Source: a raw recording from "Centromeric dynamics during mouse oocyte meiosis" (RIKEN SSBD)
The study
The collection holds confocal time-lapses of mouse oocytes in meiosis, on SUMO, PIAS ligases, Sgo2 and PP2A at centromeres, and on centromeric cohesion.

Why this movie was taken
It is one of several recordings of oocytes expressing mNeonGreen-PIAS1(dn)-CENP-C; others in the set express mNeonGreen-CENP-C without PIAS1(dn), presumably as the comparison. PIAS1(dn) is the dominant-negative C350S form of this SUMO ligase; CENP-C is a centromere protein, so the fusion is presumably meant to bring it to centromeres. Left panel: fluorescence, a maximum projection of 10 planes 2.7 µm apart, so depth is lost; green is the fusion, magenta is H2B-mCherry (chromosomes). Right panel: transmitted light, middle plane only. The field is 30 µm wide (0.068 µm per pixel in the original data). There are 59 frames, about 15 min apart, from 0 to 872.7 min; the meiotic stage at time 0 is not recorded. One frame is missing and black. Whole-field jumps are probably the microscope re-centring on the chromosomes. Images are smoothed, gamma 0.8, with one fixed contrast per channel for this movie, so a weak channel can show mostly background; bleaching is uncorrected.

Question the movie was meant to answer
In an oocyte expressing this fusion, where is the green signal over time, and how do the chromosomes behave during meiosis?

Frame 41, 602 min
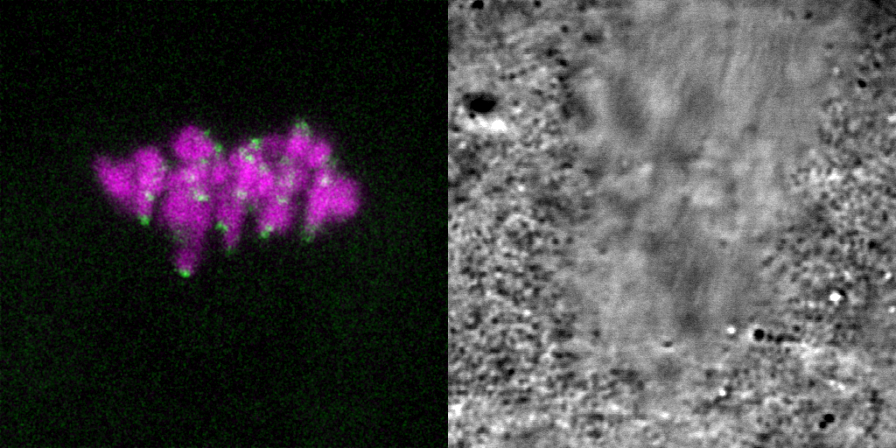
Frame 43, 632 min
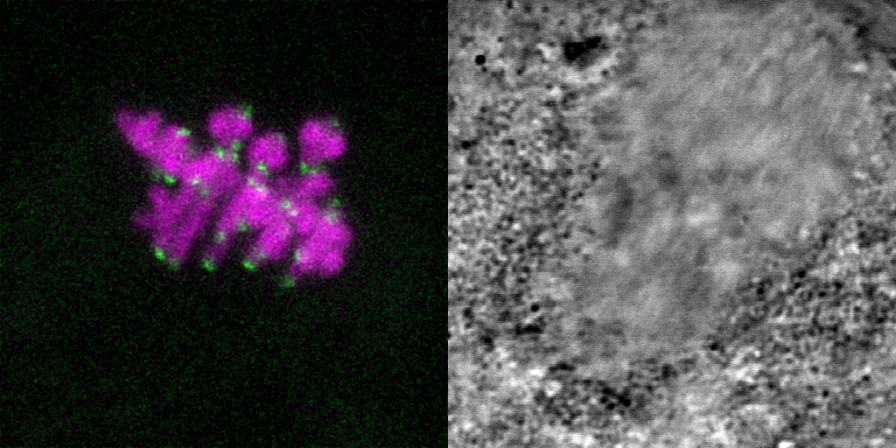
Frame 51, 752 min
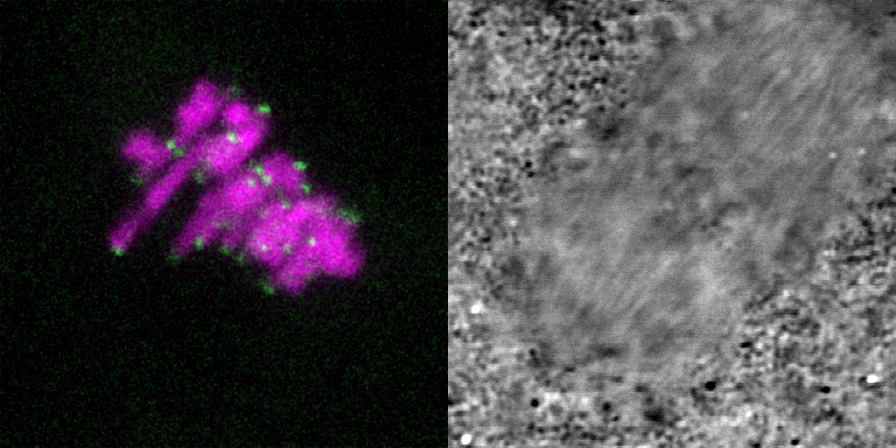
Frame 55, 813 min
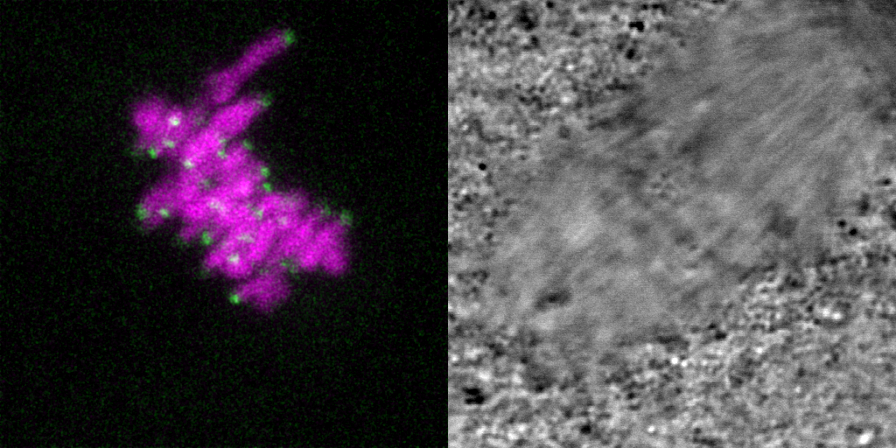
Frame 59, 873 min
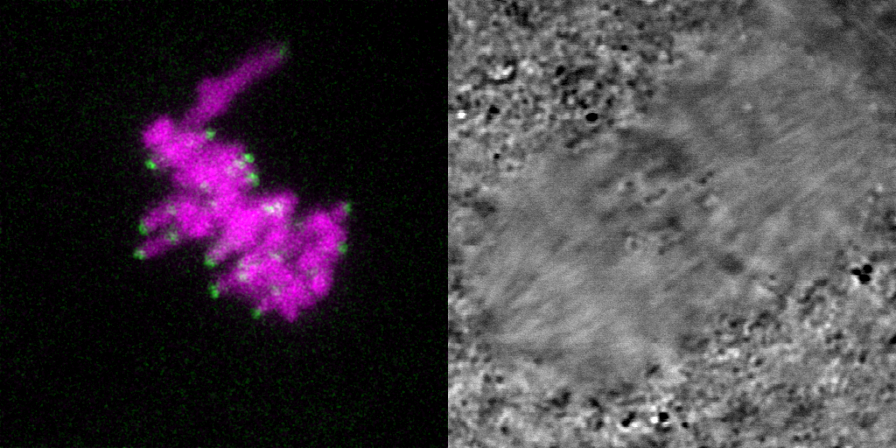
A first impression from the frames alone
One chromosome, probably a bivalent, is stretched to many micrometres without coming apart. Seen: at 782 min a thin H2B line seems to join two fusion foci about 12 µm apart across the plate. From 813 to 873 min a rod with a leading fusion focus stays out toward the opposite pole. By 843 min it shows a thin leading arm, a bulge, and a thin tail back to the plate, about 8-9 µm in all. Inference: a telocentric bivalent joined at one chiasma and pulled unequally would have this shape, with a thin centromere-side arm, a bulge of joined distal arms and a trailing partner. If so, chromatin and arm cohesion tolerate extreme extension for an hour or more without separase. A univalent overlapping the plate is still possible.

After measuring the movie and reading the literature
A stretched chromosome persists in an arrested oocyte
In one mouse egg cell that did not divide during the recording, one chromosome body, probably a still-joined pair, stayed pulled out from the row of chromosomes toward one side in five consecutive images over an hour.

Meiosis I bivalents are two homologues joined by chiasmata and pulled toward opposite poles; oocyte spindles normally stretch them (PMC12457643). The decisive tests of an extreme stretch, raw planes and FISH for both homologues, cannot be run on this projection.

One rod in one oocyte is real. In 5 of 5 frames from 813 to 873 min its tip lies 8.8-10.1 µm from plate centre. A narrow arm leads to a bulge with 1.7-2.5 times the arm's cross-sectional H2B, and beyond it H2B falls to 0.48-0.72 of the bulge in all five frames. Frame 55 does not narrow there, and plate light may add to the tail. The persistence makes chance overlap unlikely, though projection could still join two neighbours. The object carries 6.8-7.6% of projected chromatin, nearer a bivalent than a univalent but at the upper end for isolated early bivalents. In three siblings, projected mass separates meiosis I bivalents from meiosis II bodies by 2.4-3.4-fold. I put an unequally stretched bivalent at about 70%.

Several measurements go against the stronger reading. The partner centromere is not found: on-axis foci at the expected distance occur in 4 of 5 frames, but axes rotated toward the plate hit in 14 of 25. The 12 µm thread at 782 min is lost in the plate for about 5 µm, and a sibling and a control give similar false 12 µm pairs. The rod on the other side in frames 47-53 vanishes by 54, so whether one chromosome switched sides is unknown. The resolved length, 7-8.6 µm, is within the range of candidate stretched rods in 3 of 5 other oocytes, including both controls. My rod finder missed the visible rods in this movie, so oocytes cannot be ranked by stretch.

What differs is time. All five other oocytes reach anaphase I; this is the only one of four fusion oocytes that does not. There is no matched arrested control, so a longer look at ordinary stretching is enough to explain why only this oocyte shows it, and the fusion cannot be blamed. Separase activity, cohesin and microtubules were not measured.

The nearest opened paper, PMC3816256, reports increased stretching of intact bivalents, Rec8 retained, with delayed anaphase, in Sgol2-deficient oocytes. What is left is one bivalent-like body held off to one side for an hour. The source paper was not found; the record does not mention it. This is a single, modest new case of a known kind.

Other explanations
1) Univalent overlapping the plate (about 15%). For: one assigned focus; a rod leaves one side (53-54) before one appears on the other (55), as a mono-oriented chromosome might. Against: bulge 1.7-2.5 times the arm and a tail beyond it in 5 of 5 frames, mass share. Projection under-counts thick bodies, so mass alone does not exclude it. Test: planes, FISH.
2) Two chromosomes overlapping in projection (about 12%). For: planes 2.7 µm apart; false 12 µm rods occur elsewhere; mass at the upper end for one bivalent. Against: relation of arm, bulge and tail kept over 5 frames. Leading explanation for the 12 µm line.
3) Ordinary stretching watched for longer (compatible with the best explanation). For: candidate rods in 3 of 5 other oocytes, one control with arm and bulge, 8.7 µm. Against: none stays displaced for an hour, but none had the time.
4) Reduced Sgo2/MCAK function increasing stretch. For: known in Sgol2-deficient oocytes. Against: neither imaged here, 3 of 4 fusion oocytes divide. Untestable.
5) Splicing, saturation or re-centring (<3%): shape repeats in 5 frames; saturated pixels under 0.2%.
6) Light damage or poor health as cause of the arrest: not excluded.

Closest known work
Nearest, PMC3816256 (opened in passages): Sgol2-deficient mouse oocytes show increased bivalent stretching, chiasmata looking terminalised, no drop in Rec8, delayed APC/C activation; stretch is limited by Sgol2 through MCAK. Same: over-stretched, intact bivalents with delayed anaphase. Left as new: only that one bivalent-like body stays displaced to one side for an hour in one arrested oocyte, with a visible arm, bulge and tail.
PMC12457643 (opened in passages): the elongating spindle normally stretches homologous pairs; Kif11 haploinsufficiency delays or blocks anaphase and prevents stretching in the outer plate. Same: stretching is ordinary. Differs: less stretch, not more, at the outer plate.
PMC3898714 (opened in passages): univalents in Mlh1-/- oocytes move from one end of the spindle to the other, with long arrest; relevant to the univalent rival, but many univalents.
PMC7363986 (abstract only): stretched bivalents and attachment errors in vitrified oocytes.
PMC5222697 (abstract only): SUMO/PIAS and congression in C. elegans oocytes.

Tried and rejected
Automated focus-to-focus rod search: found none in the main movie, including rods visible by eye, so it failed its positive control; elsewhere its output is candidates only, and its medians are not used. Partner-focus search and rotated-axis null: no better than axes turned toward the plate, and no on-axis focus in frame 57; rejected as evidence. H2B mass as a decisive univalent test: separates classes by median, but projection, H2B level and possible single chromatids make it supporting only. Frame 53 as one continuous 12 µm thread: unproven. Straight-axis profiles: tail clear only in frame 57, superseded by bent-axis profiles in five frames, whose axes were hand-set. Identity of the rod across frame 54: not testable at 15 min.

